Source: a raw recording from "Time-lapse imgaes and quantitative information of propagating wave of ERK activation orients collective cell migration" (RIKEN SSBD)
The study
A collection of time-lapse recordings of MDCK (dog kidney epithelial) cells, made to study how ERK activity relates to collective cell migration. Other recordings in it co-image myosin light chain, compare DMSO with an ADAM10 inhibitor, or activate ERK with light.

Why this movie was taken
It is the circular-micropattern recording. Live MDCK cells expressing EKAREV-NLS, a nuclear FRET biosensor of ERK kinase activity, grow as an island on a circular-patterned substrate. Single panel: colour is the nuclear FRET/CFP ratio on one fixed scale, from blue (0.85 or less, low ERK activity) through cyan, green and yellow to red (1.45 or more, high). The deposited ratio images were top-hat and median filtered and background-masked, so black is both cytoplasm and cell-free surface; cell outlines are not visible. Touching nuclei can merge, debris can pass the mask, and nuclear outlines can flicker. 161 frames at the archive-listed 3 min interval, 0 to 480 min, without per-frame timestamps; 0.91 µm per pixel (field about 364 µm wide). No drug or stimulus is recorded; time since plating is unknown.

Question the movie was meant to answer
How does ERK activity vary between cells, across the island and over time, and how, if at all, does it relate to the movement of the nuclei?

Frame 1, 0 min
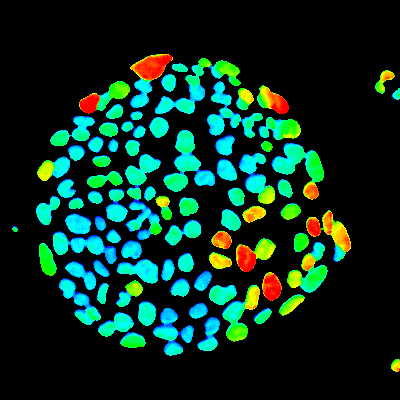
This is a confined epithelial sheet: well over a hundred MDCK cells packed into a disc roughly 280 µm across, held there by the adhesive pattern. In such sheets, cadherin junctions link neighbours mechanically while each cell crawls on the substrate, so confined cells can keep moving but can only rearrange or circulate. ERK sits at the end of the EGFR–Ras–Raf–MEK cascade. EKAREV-NLS is phosphorylated by active ERK in the nucleus, which raises its FRET/CFP ratio, and phosphatases reverse this, so each nucleus gives a running readout of its cell. In other MDCK work, stretch and shed EGFR ligands pass ERK activation from cell to cell as waves, and ERK-driven contraction helps orient migration against the wave. The movie tests whether activity and movement are coupled here without a free edge to advance into.

At the start, ERK is low in most cells but clearly uneven. Strongly active cells cluster in one sector, from the rim inward toward the centre, where nuclei are fairly large and widely spaced; the crowded opposite side is mostly quiet. A few isolated rim cells are also high. The cluster could be a wave caught in passage or a stable low-density domain; one frame cannot show which, nor any movement.

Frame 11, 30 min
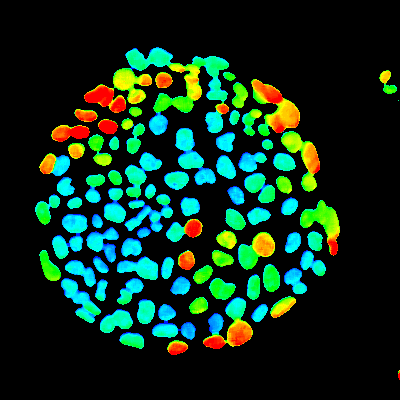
The first cluster was a transient ERK episode, not a stable low-density domain: the active state passed between neighbours while the cells themselves stayed nearly in place. Outer members of the cluster fell towards baseline, while a quiet cell near the island's centre jumped to high ERK by 9 min and a second followed by 18 min, so the activity shifted inward. Shutdown took longer, roughly 15–30 min per cell. Relay also ran along the rim on both upper flanks: upper-right rim cells fired one after another from about 6 min, and in the upper-left sector activity spread from a few high rim cells to a group of rim and near-rim neighbours, mostly between 15 and 24 min.

Local relay through shed EGFR ligands or junctional pulling would explain this neighbour-to-neighbour recruitment; the sensor cannot separate them. Most of the crowded side stayed quiet.

Most interior nuclei shifted only 1–3 µm, recruited or not, showing no clear link to ERK yet, while several rim nuclei on the right moved 7–10 µm counterclockwise. The largest high rim cell at the top was probably mitotic rather than ERK-active: its signal filled a pointed outline, rounded up, lost its ratio from 21–24 min and split into two low bodies by 27–30 min. Another large nucleus near the rim was replaced by two smaller ones by 6 min, also probably a division.

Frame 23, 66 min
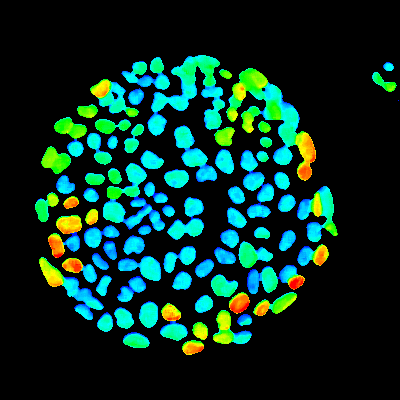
ERK pulses are now running mainly through the rim and the row or two inside it, while most of the interior settles to baseline. The upper sector and the two central cells wind down over roughly 20–30 min. On the formerly quiet crowded side, a rim-adjacent cell fires by 42 min and several close neighbours follow by 66 min. Along the opposite lower rim, separate cells switch on in turn at about 54, 60 and 66 min, consistent with local relay.

Three large, round, high-ratio cells fall to low and resolve into small bodies: one in the right interior and one in the upper left at about 42–45 min, and one at the lower rim by 51–54 min. All are probably divisions. Part of their earlier signal may be mitotic, since Cdk1 can also phosphorylate EKAREV, so not every high cell was necessarily ERK-active. Beside two of them an adjoining cell becomes strongly active about 6 min after the split; beside the third, neighbours were already high. Pulling during division could trigger firing, but so few cases cannot exclude coincidence.

Interior nuclei move only about 1–5 µm, so the pulses travel through the sheet without carrying cells. Rim nuclei on the right and lower flank, however, already drift counterclockwise, many by 8–16 µm.

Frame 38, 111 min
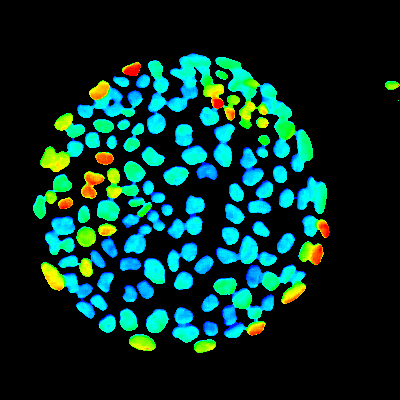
ERK activity now passes inward as a local wave on the crowded side, so the interior is reachable although most of it stays at baseline. Around 66 min the high cells there lie near the rim; quiet inner neighbours fire by about 81 and 90 min, and one further in by 111 min, roughly 1 µm/min overall. Cells next to this path light up in turn too. The timing fits neighbour-to-neighbour relay, but one recruited nucleus has become large and round, so mitotic kinase may contribute there.

Along the lower rim, by contrast, most active cells shut down over 20–30 min. ERK can fire again: an upper rim cell falls by 81 min and is high again by 111 min. A few rim cells stay high much longer, perhaps through sustained ligand or edge tension.

Nuclei along the lower rim keep drifting counterclockwise, about 6–15 µm in 45 min, while central ones barely move and left-rim ones show no consistent direction. High- and low-ERK cells drift together, so movement does not simply follow each cell's own ERK level.

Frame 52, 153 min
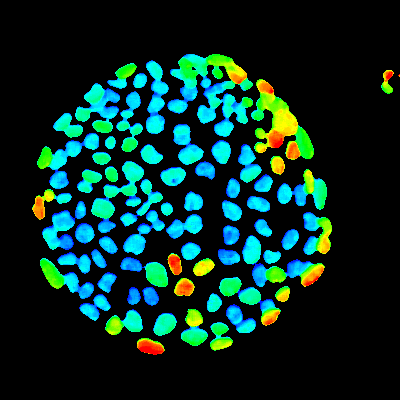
The sheet now relays ERK activity from the lower rim well into the formerly quiet interior. A rim cell peaks by 117 min, the cell just inside it follows by 132 min, and deeper neighbours fire at about 138, 147 and 153 min. That is roughly 2–3 µm/min, faster than the earlier crowded-side wave, which dies out by about 132–138 min without crossing the centre. Most cells along this new path stay nearly in place, so activation is passed on rather than carried inward.

Along the upper right rim, activity restarts by 126 min as the inner group there winds down, then recruits cells mostly clockwise and inward. Lower-rim cells also switch on in a partly clockwise order, reaching one further round by 147 min.

Lower-rim nuclei meanwhile drift counterclockwise at much the same rate as before, about 4–16 µm in 42 min. The few newly recruited interior cells move about 2–7 µm back toward the side the wave came from, while quiet ones mostly move 1–5 µm. Movement against the activation fits the wave-guided migration known from other MDCK sheets (PMC6387119), but the drift began earlier and low-ERK neighbours share it, so causation remains open.

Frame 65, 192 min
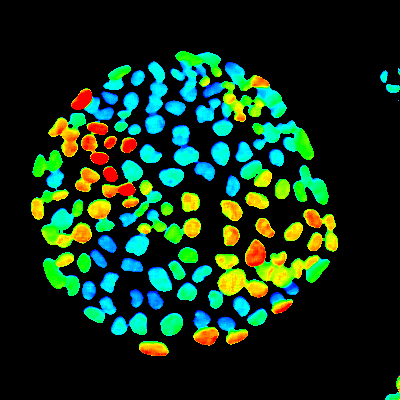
ERK activity now sweeps the sheet as broad waves, a step up from short local relays. One spreads inward from the lower interior and fires cells near the centre by about 165–186 min. A second runs clockwise and inward from the upper right rim. They meet in the right interior at about 180 min. Cells behind both fall back over roughly 20–30 min and have not refired by 192 min, so the waves probably leave a refractory wake. A third wave starts beside the left rim by 159 min and recruits the crowded upper-left cells by 192 min, at about 2–3 µm/min. The upper central cells stay quiet.

Nuclei in the first two waves shift mostly about 3–8 µm, largely back toward the wave's source, against about 1–3 µm for quiet ones. Upper-left rim nuclei move about 0–8 µm, mostly counterclockwise and so against the third wave. This strengthens the case for wave-guided movement, but lower-rim cells still drift counterclockwise whatever their ERK level. One greatly enlarged high signal in the lower right, spread over a lobed outline from about 171 min, may be entering mitosis, so its ratio is ambiguous.

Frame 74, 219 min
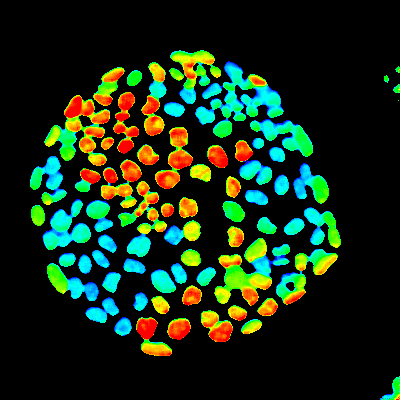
The third wave now crosses the previously quiet upper centre. Crowded-side cells pass activation to central neighbours by about 198–204 min, and cells further across fire by 210–219 min, a pace near 4 µm/min. It also reaches the upper-left rim. Cells nearest its origin return to low, as does the right interior after the two earlier waves. The front now borders that recently active territory, where most cells stay low; refractoriness could explain this, or the front may simply not have arrived.

A further wave runs clockwise through the lower rim and the rows just inside it, from about 198 to 219 min, at a similar speed. Part of this sector was active roughly an hour or more ago, so refractoriness is probably temporary.

Lower-rim nuclei meanwhile move about 6–17 µm counterclockwise, against this wave, while several central nuclei shift up to 6 µm toward the third wave's source. The opposition now recurs across sectors, but lower-rim drift preceded this wave, so ERK may reinforce rather than initiate it.

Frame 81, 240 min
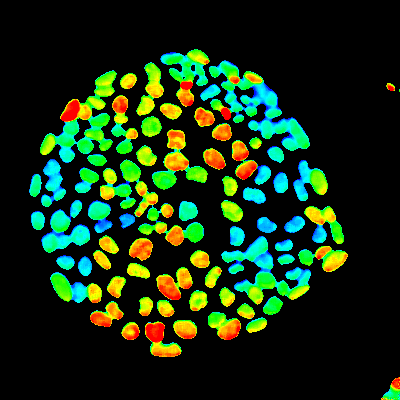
The third wave and the lower-rim wave now link up below the centre, where quiet cells between the two fire at about 222–225 min. From there and from the rim, activation spreads clockwise through the lower-left interior, reaching cells roughly 90 µm away by 240 min, at about 4 µm/min; along the rim itself it runs at roughly half that speed. Much of the crowded upper left and the centre falls back behind the front.

On the far side the third wave slows, recruiting only a few more upper-right cells, while most of the recently active right interior stays low. Slowing at this border fits incomplete recovery beyond it, without excluding late arrival. Separately, a few right-rim cells switch on by 234–240 min.

Rim nuclei now drift counterclockwise around much of the edge, up to about 10 µm in 21 min, and lower-interior nuclei move 4–8 µm the same way. Quiet interior cells move less, typically under 2 µm. The movement opposes both waves, but it also resembles shared rotation of the sheet, which some low-ERK cells join, so the cause stays unresolved.

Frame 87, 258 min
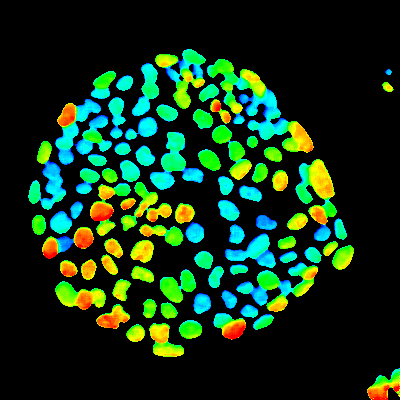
The sheet now refires territory that earlier waves had crossed, so refractoriness is temporary. The lower-left wave reaches the left rim by 255–258 min at about 3 µm/min, near where the third wave began roughly 100 min ago, while cells behind it in the lower interior fall back. Several cells near the centre also become high around 252 min.

In the right interior, active about 70 min earlier, right-rim activity recruits inner neighbours by 255–258 min. The third wave also edges in, with cells past its border brightening from 249 to 258 min, at roughly 2 µm/min. One large right-rim signal abruptly fills a long outline at 249–252 min, so its high ratio may mark mitotic entry rather than a relay step.

Nuclei now circulate counterclockwise around nearly the whole rim, up to about 9 µm in 18 min, with upper-interior cells following and central ones barely moving. This opposes the left-side wave, but part of the right-rim activation spreads counterclockwise, with the drift. Opposition is therefore not universal, which suggests a mechanically shared rotation that ERK waves may modulate.

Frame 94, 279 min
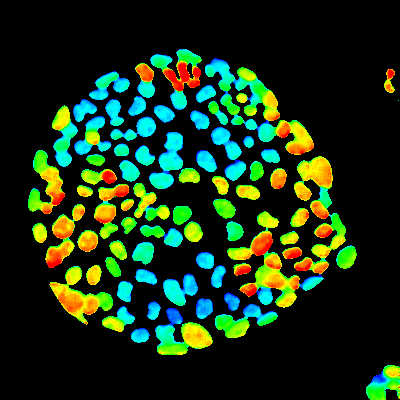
The sheet now refires in broad bands on both sides, about 80–100 min after the same sectors were last active, while the lower interior behind the left wave falls to baseline. Cells along the left flank switch on in order, from about 264 min to further up the rim and into the crowded interior by 270–279 min, roughly 3 µm/min clockwise. On the right, rim activity recruits inner neighbours by 270 min and deeper lower-right cells by 273 min. Cells just right of centre also fire around 270–276 min. Relay plus a recovery period would explain this repetition.

Nuclei on the left still move about 3–8 µm counterclockwise, and right-interior ones about 2–7 µm, mostly back toward the rim source; both oppose the spread, but quiet cells also drift a few micrometres.

Two lower-rim nuclear signals suddenly fill large, often pointed outlines, perhaps sensor released at mitotic entry, though mask spread is possible. A tight upper-rim cluster jumps to high together between 273 and 276 min, next to a rim cell already high by 270–273 min; the 3 min sampling cannot resolve relay within it.

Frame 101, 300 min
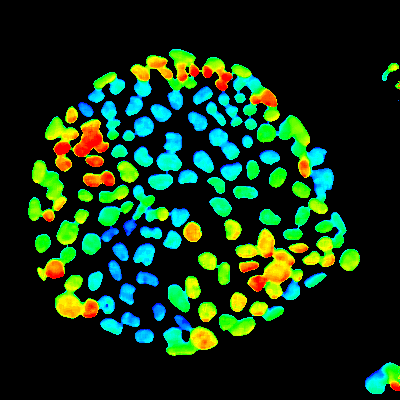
The lower interior refires about 60–80 min after the previous passage, as the lower-right domain relays ERK activity clockwise and inward. Quiet cells beside it brighten from about 282–288 min and those nearer the midline by 294–300 min, roughly 2–3 µm/min. On the left, the wave climbs into the upper-left crowd at 285–300 min while the left interior falls to baseline. The upper right flank also shuts down.

Neighbours on both sides of the upper-rim cluster follow it, those clockwise at about 285 and 297 min, which suggests real ERK relay there.

Newly recruited lower cells move about 3–6 µm toward the wave's source, and left-flank cells drift about 4–10 µm counterclockwise, against theirs. Quiet cells behind the left wave drift similarly, so shared rotation still explains much of this.

The enlarged right-rim cell loses its ratio from 288 min and resolves into two low bodies by about 294 min, probably a division; an adjoining nucleus fires at 297 min, although waves are frequent here. The pointed lower-left signal draws into a compact round body by 294 min. That fits mitotic rounding, but it has not divided.

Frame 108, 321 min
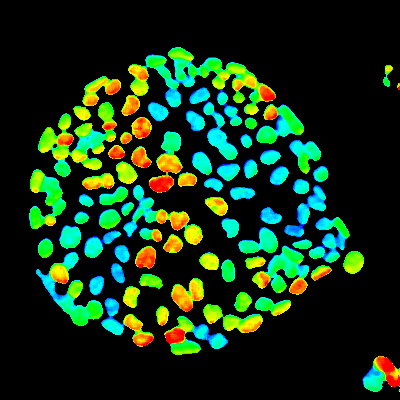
Two ERK waves now converge on the centre, forming a high-activity band from the upper-left rim to the lower rim. From the upper-left crowd, neighbours fire inward from about 306 to 321 min, at roughly 3 µm/min; from the lower right, central and lower cells follow from about 306 to 318 min at a similar pace. Much of the right interior and part of the crowd behind them shut down. The upper centre's edge refires about 100 min after its last passage, supporting relay limited by recovery.

Recruited lower cells move about 4–5 µm back toward their source and upper-left rim cells about 5–14 µm counterclockwise, but quiet left-interior cells also drift 2–4 µm, so shared rotation remains a strong explanation.

The large lower-rim cell loses its high ratio and resolves into two low bodies, probably a division. An adjoining cell fires by 312–315 min, but the arriving wave could equally explain that. The rounded lower-left cell also falls and stretches along the rim, consistent with mitotic exit, though daughters are not clearly separated.

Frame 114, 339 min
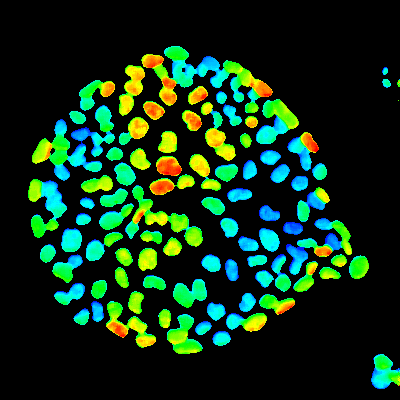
The ERK band formed when the two waves met now pivots clockwise about the island's centre. Its upper arm leaves the upper-left crowd, which falls toward baseline, and fires successive upper-central cells from about 324 to 339 min, at roughly 4 µm/min. Its lower arm crosses into the lower-left interior at 324–339 min, about 3 µm/min, nearly 100 min after that area last fired, while cells behind it decline. Relay into recovered territory would produce such sweeping, but two cells at the pivot stay high throughout. Separately, cells on the right and lower-right rim fire by 333–339 min.

Newly recruited cells in both arms move about 2–5 µm, mostly toward their sources, whereas quiet right-interior cells move only about 2 µm, modestly favouring ERK modulation. Left and upper-left rim nuclei still drift about 3–11 µm counterclockwise whatever their ERK level; those on the right rim move less and less consistently.

The stretched lower-left signal breaks into compact, low-ratio bodies from 327 min, consistent with sensor returning to nuclei after mitosis, though daughters cannot be assigned.

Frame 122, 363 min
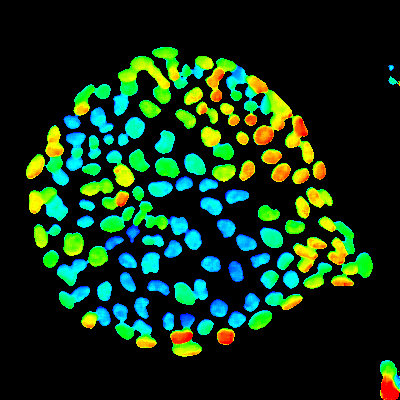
The right interior now refires roughly 80–100 min after its last passage, recruited from two sides, again consistent with relay limited by recovery. The upper arm crosses its previous edge by 342 min and upper-right cells follow at 354–360 min, roughly 3 µm/min. Right-rim activity meanwhile spreads clockwise from about 348 to 363 min, and lower-right cells fire from 354 min. Behind these fronts the centre shuts down, including the two persistent pivot cells, which fall from about 348–354 min. The lower arm fades through the lower-left interior, extending only to a few cells further left.

Movement depends on where and when cells fired. Several upper-central and left-central cells recruited at 339–345 min move about 2–3 µm toward their source. Right-interior nuclei shift only about 1–3 µm without a common direction, no more than quiet ones, but many fired only in the last 10 min, so any response may still be developing. A right-rim nucleus moves about 17 µm counterclockwise, against the local wave.

One lower-rim nucleus becomes compact, round and strongly high by 351 min, so mitotic kinase may contribute there.

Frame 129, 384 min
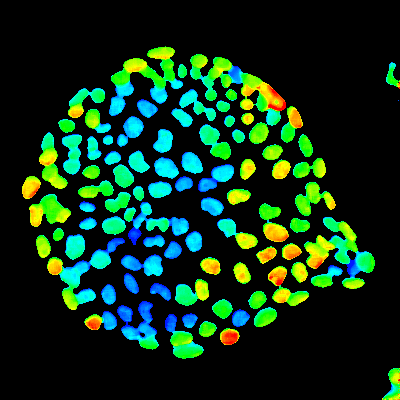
The right-hand ERK wave now crosses the right interior inward and clockwise, turning quiet cells on in sequence. A large cell inside the rim fires at 366 min, inner neighbours at 369–372 min, deeper ones by 378 min and one below the centre by 381–384 min, roughly 3–4 µm/min. The upper-right crowd shuts down behind it, and the left interior also settles. Beside a cell that fired by 372 min, central neighbours active in the last pivot stay low through 384 min; incomplete recovery could delay the front there.

Early-recruited right-interior cells move about 6–10 µm back toward the rim, while later and quiet inner ones mostly shift 1–5 µm. That contrast supports ERK-modulated movement, with most displacement in cells that had longest to respond, but some drift precedes activation and cells nearer the rim share its rotation; left-rim nuclei move about 5–19 µm counterclockwise.

The round lower-rim nucleus stays high without dividing, so mitosis remains unproven; its high neighbour falls without visibly splitting.

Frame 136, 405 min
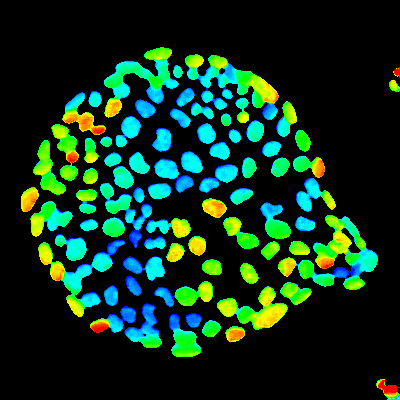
The right-hand ERK wave now enters the centre, so the quiet cells there were only delayed. One beside the front fires by 387 min, the next by 390 min, and neighbours deeper in and toward the upper centre by 402 min. This pace, roughly 1.5–2 µm/min, is about half that in the right interior, which now shuts down from the upper side. Slow relay through incompletely recovered cells would fit, as much of this region was active during the last pivot.

On the opposite flank, the left rim brightens by 387–390 min, then inner neighbours and the upper-left crowd fire in clockwise order through 405 min, about 3–4 µm/min. This sector refires after roughly 80–110 min.

Newly recruited central cells move about 2–6 µm toward their source, while quiet upper-central ones barely move. Quiet lower-interior cells still drift 3–4 µm, however, and left-rim nuclei move 5–11 µm counterclockwise, so ERK modulation remains entangled with shared rotation.

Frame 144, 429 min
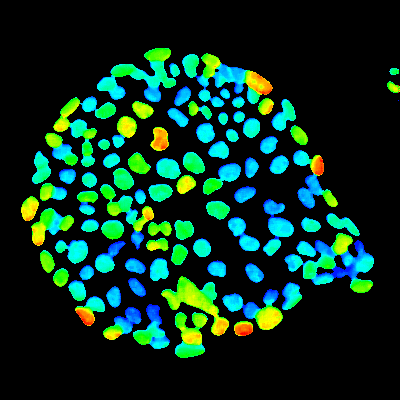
The sheet now has two ERK waves closing on the upper centre, roughly 80–95 min after it last fired, which again fits relay limited by recovery. The central wave recruits two adjoining small-cell pairs by 414–420 min, another beyond them by 420–426 min, and cells toward the upper centre by 417 min, about 2–3 µm/min. From the upper-left crowd, inner cells fire at 414 and 420 min, near 3 µm/min. The right interior and much of that crowd shut down. Lower-rim cells switch on clockwise from about 414 to 426 min.

Newly recruited central pairs move about 3–4 µm toward their source, but quiet lower-interior cells drift 3–5 µm similarly. Left and lower rim nuclei move about 3–13 µm counterclockwise and upper and right ones mostly 1–8 µm, so shared rotation explains much of the motion here.

One swollen lower-interior nucleus abruptly fills a large pointed outline at 426–429 min, probably releasing sensor at mitotic entry; its ratio is therefore ambiguous. A large lower-right rim signal rounds up by 414 min, also suggesting mitosis, but has not divided.

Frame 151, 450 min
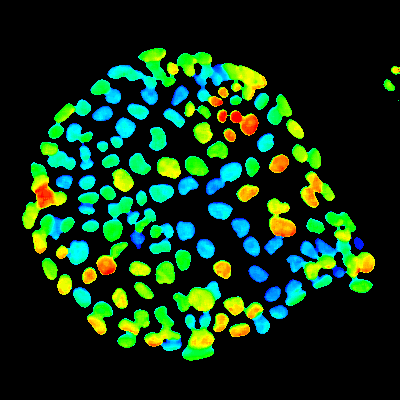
The sheet now refires in three territories at once, again following relay into recovered cells. In the lower-left interior, last active about 110 min ago, one cell fires by 435 min, neighbours by 438–444 min, and cells nearer the left rim by 447–450 min, clockwise at about 3 µm/min. Right-rim cells fire by 438–444 min and recruit inner ones through 450 min, near 5 µm/min, after only 70–80 min. Just inside the high upper-right rim cell, a tight cluster of small cells jumps at 447–450 min, about 95 min after that region last fired. The upper-left crowd and central pairs fall.

Newly recruited lower-left cells move about 2–8 µm, mostly toward their source, but those in the right interior move only about 1–4 µm, mostly back toward the rim, and quiet neighbours drift similarly. Left and lower-left rim nuclei still move about 3–16 µm counterclockwise.

The large lower-right rim cell loses its ratio from 435–438 min and resolves into smaller low bodies by 444 min, probably a division. Adjoining cells fire around 441–447 min, but a wave is crossing this sector, so the pairing says little about cause. The pointed lower-interior signal compacts into a round body, supporting mitosis.

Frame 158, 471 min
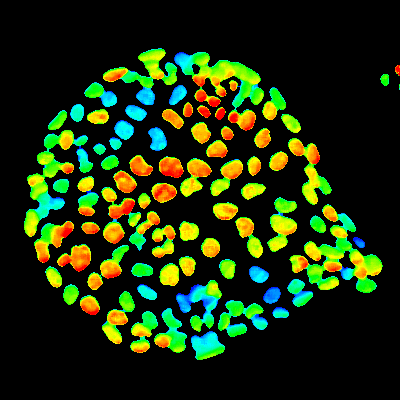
The centre now fires almost in unison, as a right-hand front and the lower-left wave converge. Just right of centre, quiet cells switch on by 453–456 min; successive central cells follow by 462–465 min and those left of centre by 471 min, about 5 µm/min. From the lower left, inner neighbours fire by 462 min and cells toward the crowd by 468–471 min, near 4 µm/min. The upper-left crowd and lower-right interior stay mostly low.

Several central and upper-central cells fire again only 30–50 min after their previous onset; one is still falling at 462 min and strongly high by 465 min. Recovery can therefore be much shorter than the 80–110 min between many passages, which may reflect wave arrival instead.

Newly recruited central cells move mostly about 2–5 µm, largely toward the right-hand source, while quiet interior ones move about 1–4 µm, so the difference is modest. Left and lower-left rim nuclei still move about 4–20 µm counterclockwise, so rotation continues.

The rounded lower-interior cell falls and breaks into low bodies, probably dividing. A large lower-rim signal peaks by 456 min, then falls and spreads into a pointed outline, possibly mitotic entry.

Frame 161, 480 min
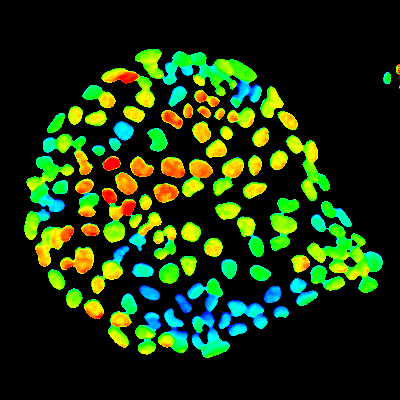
The sheet ends with the upper-left crowd refiring, roughly 65–75 min after its last wave, as activity reaches it from several sides. Just left of centre, cells at the converged front become strongly high by 474–477 min and one nearer the rim follows by 477–480 min. In the crowd, a quiet cell between two high neighbours fires by 474–477 min, and three around it rise by 480 min, about 2–3 µm/min. At least two quiet cells are bypassed, so recruitment is not uniform. The lower interior stays near baseline; its final dip is small, and the ratio flickers sheet-wide.

Newly recruited nuclei move only about 1–3 µm, while most rim nuclei drift up to about 6 µm counterclockwise, whether high or low. Over eight hours, ERK waves recur without carrying cells. Motion opposes them, and the opposition remains when the rotation shared at each radius is subtracted: around firing, nuclei head toward the wave's source about 5 µm/h faster than the rotation predicts, an excess absent 10–25 min earlier. Rotation alone therefore does not explain the movement, although nothing here shows which causes which.

The low bodies from the rounded lower-interior cell separate further, supporting division. The pointed lower-rim signal remains spread, its fate unresolved.

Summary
This confined MDCK sheet behaves like an excitable tissue. Cells pass ERK activity to neighbours and return to baseline, a typical interior pulse lasting about 27–42 min. The next pulse usually starts 75–115 min after the last, though several central cells refired after 30–50 min (420–465 min). In other MDCK work, shed EGFR ligands and mechanical pulling carry such waves, at about 2 µm/min (PMC12377714); this movie separates neither.

At 0 min, activity was mostly confined to one sector and isolated rim cells, one of them probably mitotic. Local relays followed until about 150 min, mainly along the rim and then inward. By 192 min, broad waves crossed the interior at about 2–4 µm/min, and from then on they ran predominantly clockwise. Activity circled almost the whole island: lower right at about 200 min, left flank by 270, upper left by 300, top by 330 and right by 360–365 min, with further fronts seeded at the rim. Waves converged on the centre again by 471–480 min.

The cells meanwhile began to rotate counterclockwise. Drift appeared first on the right and lower rim (0–66 min), reached nearly the whole edge by 258 min, and strengthened. Midway out, nuclei went from no rotation to about 6 µm/h, speeding up mainly once broad waves appeared, while the centre stayed slow. Several cells apparently divided.

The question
The movie clearly shows ERK varying from cell to cell and travelling in recurrent waves: compare one active sector at 0 min, broad fronts at 192 and 300 min, the right-interior front at 384 min and the centre and upper left at 480 min.

It also shows a consistent link to movement. Waves pass through cells without carrying them; nuclei that have just fired move against the wave in nearly nine of ten cases with a measurable wave direction. Shared rotation accounts for part of this. After the rotation at the same radius and time is subtracted, about 5 µm/h toward the source remains, absent 10–25 min before firing. Inward waves accompany outward movement and outward waves inward movement, which rotation cannot produce. In other MDCK sheets, cells likewise migrate against ERK waves (PMC6387119).

Exceptions and limits remain: lower-rim drift preceded the broad waves, quiet cells share the rotation, some right-rim activation ran with it (240–258 min), and late-recruited right-interior cells hardly moved (354–363 min). Nothing perturbs ERK here, so which drives which remains open.

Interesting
1. Rim rotation ran counterclockwise, while interior and rim waves ran mainly clockwise after 180 min. ERK waves may stabilise a direction of rotation, or rotation may bias relay. I am confident of the opposition, unsure of its cause in a single island. Tracking many islands, then inhibiting MEK or imposing light-driven waves of either handedness, would test it.

2. Nuclei begin moving toward the source slightly before they fire: a rotation-corrected excess of about 2 µm/h appears 3–9 min before the ratio rises and reaches about 5 µm/h over the next 20 min. An active neighbour may be pulling the quiet cell, and stretch may help fire it. I am fairly sure of the timing, but sensor lag could contribute. Imaging myosin or tension with ERK at faster intervals would test it. Division, by contrast, is not a clear trigger: some dividing cells had neighbours that fired soon after, but no more often than expected by chance.

3. The right flank's bulge flattened early (158 µm from the centre at 0 min, 138 µm at 120 min), then regrew into a crowded corner (157 µm at 240, 192 µm at 480 min). Rim flow may pile cells against a pattern defect. The reshaping is clear, its cause a guess; imaging the adhesive pattern and cell outlines would test it.

